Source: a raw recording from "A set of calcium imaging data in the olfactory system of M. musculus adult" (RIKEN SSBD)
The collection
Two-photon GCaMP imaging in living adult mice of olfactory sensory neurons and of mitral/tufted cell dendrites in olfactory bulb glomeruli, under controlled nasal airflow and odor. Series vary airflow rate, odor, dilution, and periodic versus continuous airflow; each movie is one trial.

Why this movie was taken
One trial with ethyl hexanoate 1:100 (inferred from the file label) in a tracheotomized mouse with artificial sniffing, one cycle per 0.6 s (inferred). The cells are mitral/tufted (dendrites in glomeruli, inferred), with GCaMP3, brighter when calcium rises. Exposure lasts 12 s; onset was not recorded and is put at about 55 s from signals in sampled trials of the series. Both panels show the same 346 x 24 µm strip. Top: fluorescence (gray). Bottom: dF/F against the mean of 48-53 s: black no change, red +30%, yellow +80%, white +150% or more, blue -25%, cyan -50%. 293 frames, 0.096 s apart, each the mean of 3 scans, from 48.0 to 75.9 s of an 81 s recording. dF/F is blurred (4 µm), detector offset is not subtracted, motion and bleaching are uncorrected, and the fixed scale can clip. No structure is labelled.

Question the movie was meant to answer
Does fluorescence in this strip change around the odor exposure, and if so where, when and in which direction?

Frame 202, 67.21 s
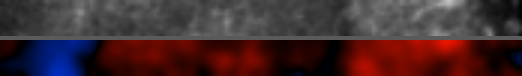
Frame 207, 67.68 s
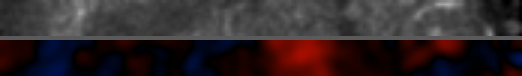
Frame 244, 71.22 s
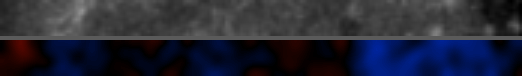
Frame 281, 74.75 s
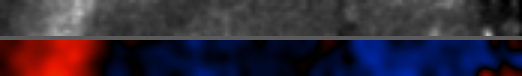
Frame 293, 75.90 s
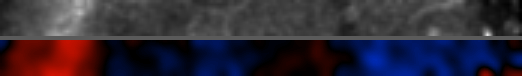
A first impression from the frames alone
Delayed sniff-locked excitation returns at a new phase, nearly opposite to the clean-air rhythm. Seen: before odor the band is high near 51.54 and 55.07 s and low near 48.76, 51.15 and 53.54 s. After odor it is low near 71.22, 74.94 and 75.52 s and high near 73.42 s. Folded on 0.6 s, the late lows fall close to where the clean-air highs were. The late crests fall at about 0.15-0.2 s of the fold, closer to the second territory's odor-driven crests (about 0.25-0.3 s) than to the band's own clean-air crests (about 0.45 s). Bursts grow to about 35%, some three times the clean-air size. Inference: the late drive may be a different input from clean-air airflow drive, for example residual odor sensed by sensitive receptor neurons once adaptation or block has lifted. A phase change from altered inhibition is also possible. Slow drift of the sniff period is the main trivial explanation, but the tissue before the second territory keeps nearly the same phase from 51.54 to 69.50 s, which argues against it. The notes say the other two trials repeat the phase change but not the strongly raised mean.

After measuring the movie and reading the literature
One glomerulus keeps reversed sniff rhythm after odor
After a 12 s odor pulse, one strongly driven patch of a mouse olfactory bulb pulsed at nearly the opposite moment of the artificial sniff in three of three trials, and about 8 s later it had only partly drifted back, while the three neighbouring areas measured kept their timing; the cause is untested.

What could not be tested comes first: there is no blank-air trial, airflow log, odor sensor or recording of receptor axons or inhibitory cells, so the cause stays open. The evidence is one glomerular territory, one odor and three trials of one field.

In tracheotomized mice with air drawn rhythmically through the nose, mitral/tufted dendrites pulse with the sniff even without odor. The first reader suggested that one territory changes its moment in the cycle after odor, and this is real. In clean air the band crests 0.106 s after the reference moment (the right territory's odor-driven crest). At 68.4-71.4 s, after odor, it crests at -0.18 s, nearly half a cycle away; at 71.4-75.6 s it is at -0.13 s. Trials 16 and 17 give nearly the same values. The crest is more than a quarter cycle away in 36 of 36 post-odor cycles across three trials. Column blocks inside the patch are reversed in 12 of 12 block-trials, and 0 of 48 outside it. Neighbours in the same frames stay within about 0.035 s of their clean-air phase, so neither the sniff clock, frame averaging nor gamma can be responsible.

Three parts of the original description change. The shift is already present during odor, in 11 of 12 cycles at 57.6-60 s, then weak and in trial 17 close to noise. The rhythm is smaller than in clean air (0.6-0.8 times); the raised mean occurs in one of three trials. And the phase keeps sliding later (period 0.607-0.614 s).

Mechanism is undecided. The near-exact inversion in a suppressed territory suggests weakened excitation exposing sniff-locked inhibition (about 35%). A further test went against it: the imaged neighbours are weaker late, and band amplitude follows the band's own mean (r 0.68-0.97), not consistently its neighbours. That favours a returning excitatory drive, such as residual odor (about 30%), but those crests come too early for weak odor, and the other strongly driven territory shows no after-excitation. A fixed-phase mixture of the old and in-odor rhythms fails in all three trials. Receptor latency changes or an ester breakdown product remain open.

The likely source, Iwata et al. 2017, could not be opened. PMC12506969 says it reports odor-caused phase shifts of this rhythm. What is left as possibly new is a reversal that outlasts odor and drifts back; ten searches of open papers are limited evidence that nobody has printed it. Blank-air trials, an odor sensor at the nostril, receptor-axon imaging and longer recordings would decide.

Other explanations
1. Residual odor driving sensitive receptor neurons (first reader's idea), about 30%. For: amplitude rises with the band's mean in 3 of 3 trials; raised mean in trial 20; crest drifts later as if concentration were falling. Against: crests at -0.18 to -0.12 s come only about 0-0.09 s after the first-sniff threshold crossing to full-strength odor (-0.214 / -0.175 / -0.184 s) and before T2's odor-driven crest at 0 s, whereas weaker odor should act later; T2, also strongly driven, shows no after-excitation (mean about -0.2). No odor measurement exists.

2. Latency change in adapted receptor neurons, or a nasal breakdown product of the ester (PMC13684750, preprint, reports delayed out-of-phase ester responses), about 25%. For: gradual rotation, recovery with rising mean. Against: the preprint finds metabolite drive weakly breath-modulated. Untested.

3. Mixture of returning clean-air rhythm and in-odor rhythm with fixed phases, about 5%. Against: they lie 144-161 deg apart and the late vector (218-223 deg) falls outside their sector, needing negative weights in 3 of 3 trials.

4. Sniff-clock slip, frame-timing error, motion or focus, under 3%. Against: B1, B2 and T2 keep phase in the same frames.

5. Indicator kinetics alone, under 2%. A first-order lag cannot move a fixed rhythm by more than a quarter cycle (established knowledge).

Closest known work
Nearest opened: PMC12506969 (passages opened), for its summary of Iwata et al. 2017 (no PMC copy found, not opened; also cited in PMC7378796, opened). Same: odor shifts the phase of airflow-driven mitral/tufted rhythm. Left as new: a near-inversion in one glomerulus that outlasts odor by about 8 s and drifts back, not mentioned in either summary.
- PMC13684750 (preprint, passages opened). Same: sniff-locked waveforms of mitral/tufted glomeruli can be out of phase, for an ester against its acid. Differs: compares odorants during stimulation, not clean air before and after.
- PMC4585128 (opened). Same: lasting effect of prolonged odor, attributed to receptor neurons, recovering over minutes. Differs: response size, not sniff phase.
- PMC4672005 (passages opened). Same: adaptation changes mitral/tufted temporal profiles. Differs: spike timing within sniffs during odor.
- PMC3610170 (passages opened). Apparent offset responses from sniff bursts in awake mice; here sniffing is artificial.
- PMC3027679, PMC8474650, PMC6397952, passages opened: no post-odor phase shift seen in what was read.

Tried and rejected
- Sniff-period drift or clock slip: rejected with internal reference territories.
- Motion: registration shifts too small, and modulation nearly flat within the band.
- Splicing, repeats and saturation: none found.
- Gamma inversion as a cause: phases unchanged without it.
- Enlarged bursts: not supported; amplitude is 0.6-0.8 times clean air.
- Fixed-phase two-component mixture: rejected by vector decomposition in all three trials.
- Neighbour strength as the source of the inverted rhythm: the test came out against it, lowering the inhibition account from 45% to 35%.
- Waveform skew to separate bursts from dips: uninformative.
- The poor pre-odor sine fit in trial 17 came from odor onset at about 54.9 s falling inside the window; ending it at 54.6 s removes it.
- The earliest odor seconds (55.3-57 s) were too steep for a reliable band phase.

